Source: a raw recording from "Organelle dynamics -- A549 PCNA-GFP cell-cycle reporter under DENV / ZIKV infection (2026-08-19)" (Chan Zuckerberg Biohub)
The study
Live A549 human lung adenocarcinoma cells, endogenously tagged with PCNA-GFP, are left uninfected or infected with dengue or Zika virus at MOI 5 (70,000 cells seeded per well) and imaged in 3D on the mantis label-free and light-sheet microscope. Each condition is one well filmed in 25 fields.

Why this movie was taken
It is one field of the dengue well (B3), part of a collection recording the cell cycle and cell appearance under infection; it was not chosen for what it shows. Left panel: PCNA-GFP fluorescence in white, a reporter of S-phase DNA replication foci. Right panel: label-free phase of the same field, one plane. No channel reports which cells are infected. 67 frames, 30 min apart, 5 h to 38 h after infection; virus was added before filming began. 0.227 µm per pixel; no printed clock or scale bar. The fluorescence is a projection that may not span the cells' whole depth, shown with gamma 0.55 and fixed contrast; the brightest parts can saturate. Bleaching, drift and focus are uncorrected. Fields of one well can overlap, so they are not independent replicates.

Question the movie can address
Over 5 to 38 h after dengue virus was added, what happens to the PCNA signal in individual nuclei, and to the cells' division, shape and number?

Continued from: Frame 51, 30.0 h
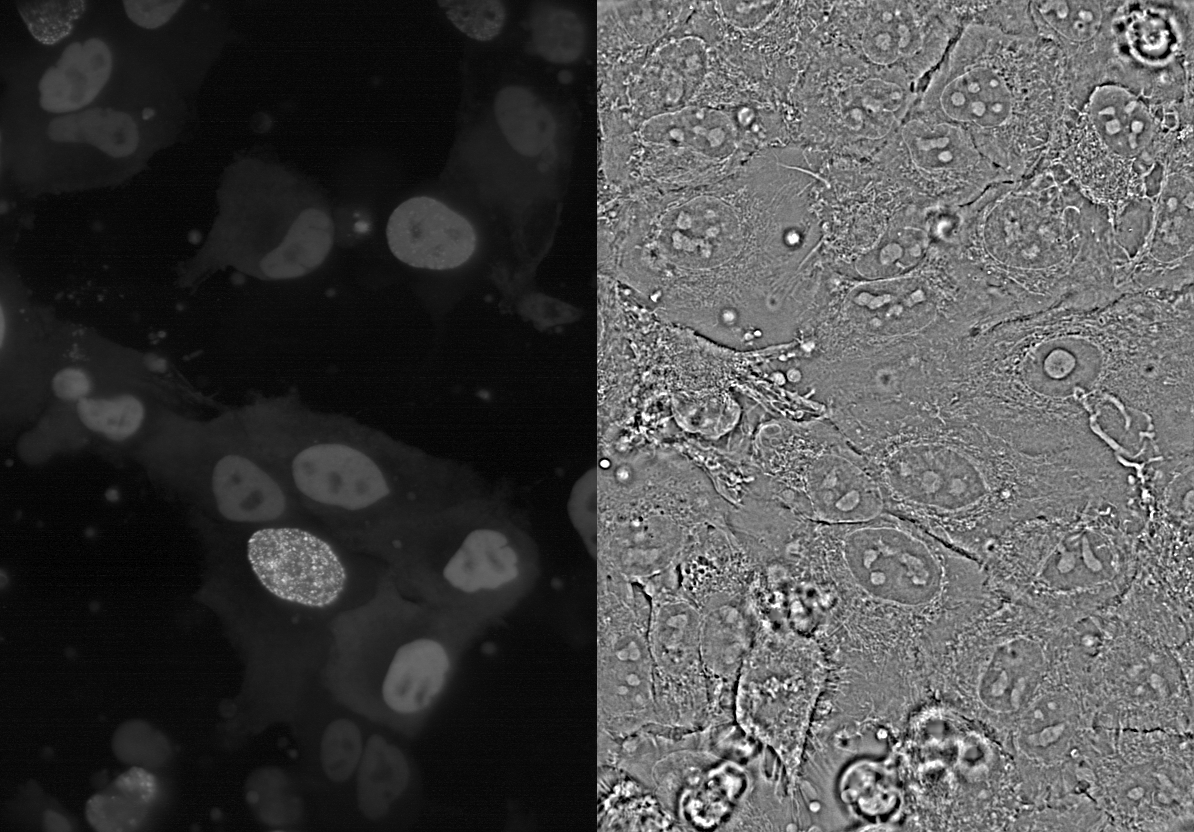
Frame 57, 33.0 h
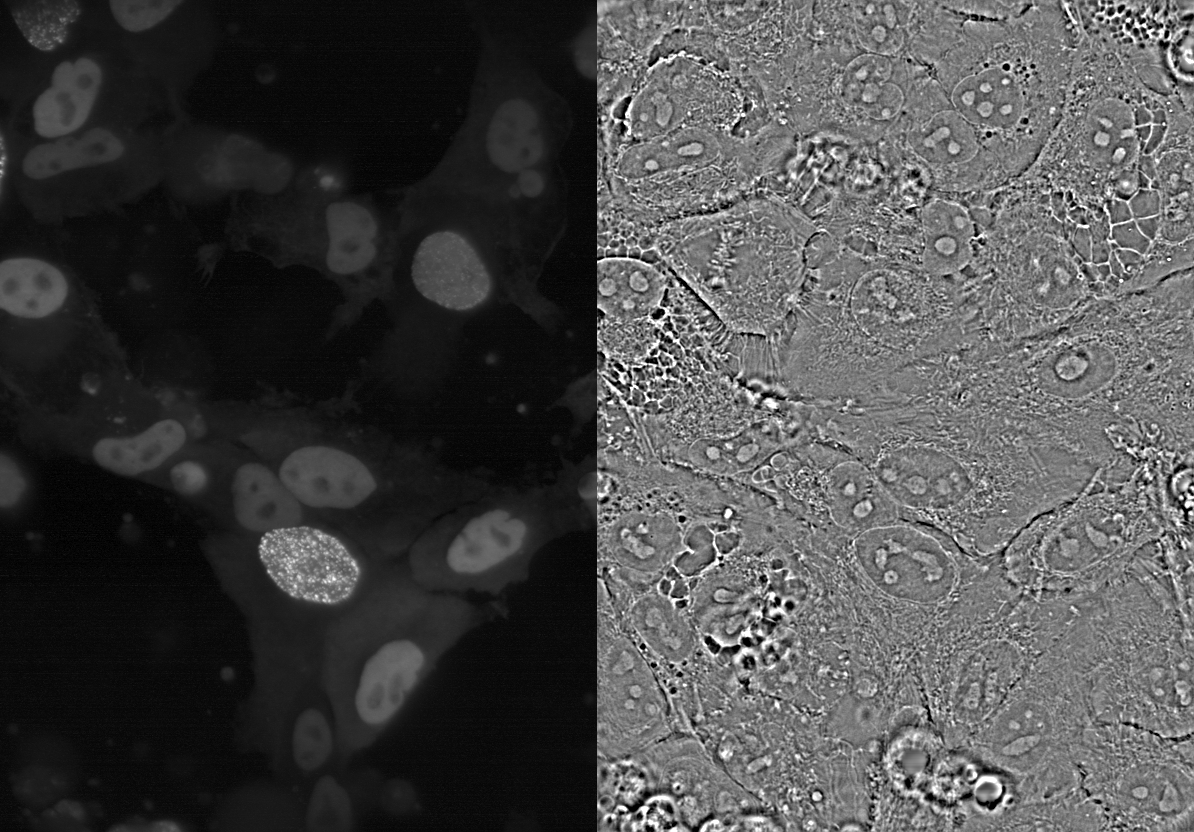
Several cells develop heavily vacuolated cytoplasm while their nuclei stay whole, a different response from the rapid apoptotic blebbing seen earlier. The upper-right cell has a honeycomb beside its nucleus by 30.5 h, some of which may be gaps between cells; a lower-left PCNA-dark cell gains vacuoles from about 31 h, and the left-edge cell a foam that coarsens after 31.5 h, though its PCNA remains nuclear. Zika infection can swell the ER into vacuoles (PMC6971992), but endosomal swelling or uptake of debris could also do this, and infection remains unmarked.

The wrinkled neighbour of the left-central pair recovers: its nucleus elongates and smooths by 31 h and shows clear nucleolar gaps by 33 h, so compression fits its earlier shrinkage better than early death.

The first-born daughter's foci sharpen further about 17 h after S-phase entry, without clearing, and are brightest near 33 h. The upper-right nucleus stays almost even, neither replicating visibly nor dividing. No PCNA-positive cell divides. Among PCNA-dark cells, the lower-left mitotic cell has flattened again by 30.5 h, and a large upper-left cell loses its nuclear outline by 33 h, retracts and forms a plate-like chromosome mass, probably entering mitosis.

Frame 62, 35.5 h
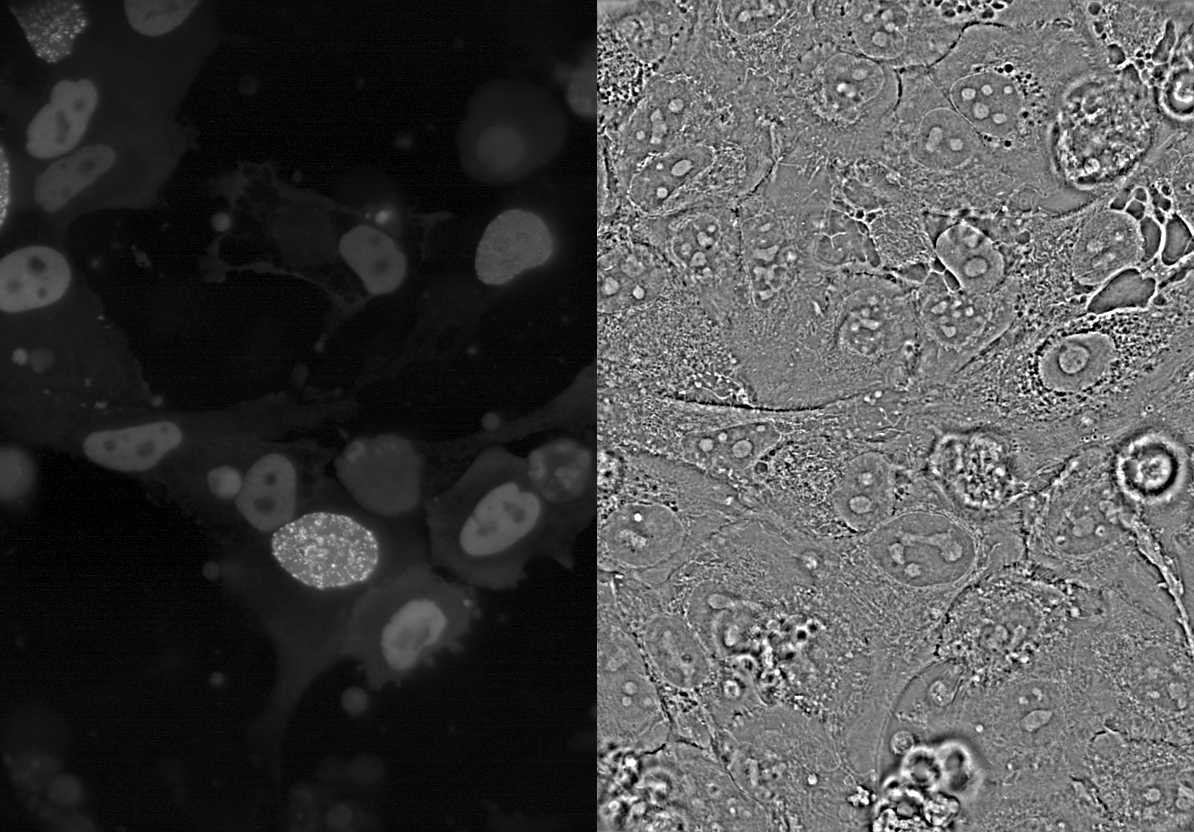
Death and division continue together, and vacuolation proves reversible in one cell. The upper-right cell with nucleolar PCNA gaps blebs by 33.5 h. The cell above the bright S-phase nucleus collapses between 33.5 and 34.0 h; it is the first-born daughter's sister, dead about 25 h after birth without ever showing bulk replication foci. The last two of the clustered nuclei are lost in a blebbing mass by 35.0 h, so none of the clustered nuclei from the three-way division remains. The first two cells then swell with dim, diffuse PCNA, probably as apoptosis gives way to secondary necrosis. A lower-right cell, one of the daughters born at 17 h, retracts with a shrunken, PCNA-rich nucleus at 35.5 h, perhaps the next death.

Meanwhile, the PCNA-dark upper-left mitosis and a central one forming a chromosome plate at 33.5 h probably each yield two daughters, with multi-nucleolar nuclei by 35.5 h.

The left-edge cell loses its foam by 35.0 h yet keeps its nucleus, so vacuolation need not lead to death. The upper-right spaces outlast the collapsed cell and enlarge, so at least some lay between cells.

The first-born daughter's nucleoplasm brightens between persistent foci after 34.5 h, suggesting some PCNA unloading. The upper-right nucleus stays even and becomes indented.

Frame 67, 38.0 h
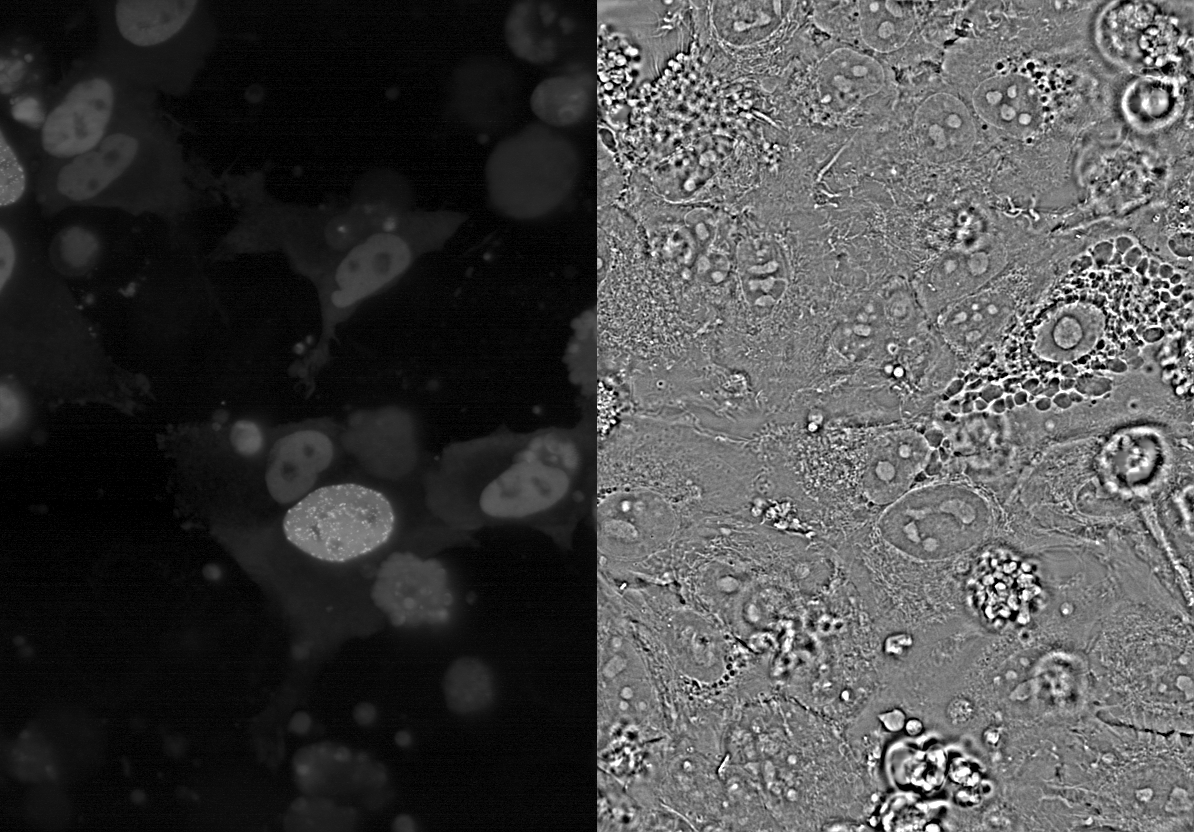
Death takes cells in different cycle states. The upper-right nucleus, which lost its replication foci at 19 to 20 h and never divided, wrinkles at 36.0 h, collapses by 36.5 h, then swells with dim, diffuse PCNA. It dies about 16 h after leaving bulk replication, so it was probably arrested rather than still in active S phase. The punctate top-left nucleus, in contrast, still carries foci when it condenses by 37.0 h and fragments, so it dies in S phase. Unresolved replication stress or infection could drive both deaths, but neither is marked. The lower-right cell with the shrunken nucleus blebs by 36.0 h and loses its nuclear PCNA boundary, confirming its death; its sister stays intact.

The first-born daughter instead nears the end of replication after about 22 h: its nucleoplasm brightens, nucleolar gaps emerge, and small foci remain mostly at the nuclear edge and around the gaps. Its S phase is complete or nearly so, only a little longer than the 16 to 20 h of two uninfected nuclei.

A PCNA-dark right-hand cell, with fine vacuoles by 36.0 h, fills with larger ones by 36.5 h around an intact nucleus. The elongated left-central nucleus disappears between 37.5 and 38.0 h, perhaps through detachment. No division is evident.

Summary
PCNA is loaded onto DNA at replication sites and released as replication ends, so these A549 nuclei report their own passage through S phase. From 5 to about 17 h the cycle ran in many cells. G1 nuclei gained puncta (5.5–8.5 h), foci coarsened, and most clamps were then released, sometimes within 30 min. In the first two cells, mitosis followed about 1 h after the last foci (8.0 and 9.5 h). PCNA filled the rounded cells and returned to daughter nuclei as import resumed.

Death became evident at 18.5 h, clustered at 20–23 h and continued to 38 h. Nuclei lobed or shrank, cells blebbed, and PCNA broke up, as in apoptosis; some remnants later swelled. It struck cells with even nuclei, including both daughters of the second mitosis, and cells still in S phase. Divisions persisted, including a PCNA-positive one around 24 h and probable PCNA-dark ones until about 34 h. Some cells vacuolated from about 30 h. S phase was long: one nucleus replicated from 6 to 22 h and divided, and a daughter born at 8.5 h replicated from 16 h until about 38 h.

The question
This movie answers partly. It shows PCNA in individual nuclei cycling through even, punctate and coarse patterns, then clearing, with three late outcomes: slow completion, early loss of foci without division, or loss during death (18.5–38 h). Division is clear at 8.0–10.0, 15.5–17.0 and 24.0 h. Shape changes include rounding, blebbing, shrinkage and vacuolation; debris builds up from about 20 h.

Net cell number is unresolved: cells divide, die and cross the field edge, and PCNA-dark cells are visible only in phase. Comparison fields help. Death rose from about 17–18 h in this and two other fields of the dengue well, whereas three uninfected fields filmed the same way had only sparse death; rough, blebbed material covered about 6–11% of the dengue fields at 38 h and 0.2–2% of the uninfected ones. Imaging stress alone is therefore an unlikely cause. Infection is unmarked, each condition is one well and the fields are not independent, so no single death can be assigned to dengue. Slow S phase is not specific to this well: two uninfected nuclei took 16.5 and 20 h.

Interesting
1. The upper-right nucleus replicated from 8.5 h, lost its bulk foci between 18.5 and 20 h without a coarse late-S pattern, stayed even and undivided for 16 h, then died. The loss is clear; early clamp unloading with arrest is a guess. It differs from HeLa cells given a low dose of hydroxyurea, which keep many small early-S foci for about 15 h (PMC3447815). Test: EdU pulses with γH2AX and dengue NS3 staining, against uninfected cells.

2. The bottom pair differed in replication at 9.5 h, one nucleus even and the other full of foci, yet the upper lost its PCNA boundary by 14.0 h and the lower by 14.5 h in apparently one cell. The even nucleus may have waited in G2 for its partner, as in classic cell-fusion experiments. The cell cleaved three ways, and the clustered nuclei it formed were lost by 35.0 h. Shared cytoplasm is probable, not proven. Test: membrane and histone labels with a CDK1 sensor.

3. Vacuoles surrounded intact nuclei, and one left-edge cell lost its foam by 35.0 h and survived. Another dengue field also had honeycombed cells late; sampled frames of the uninfected fields showed none. This could be ER swelling, endosomal swelling or debris uptake. Vacuolation is clear, its origin uncertain. Test: ER and endolysosomal reporters with viral staining, compared with uninfected wells.

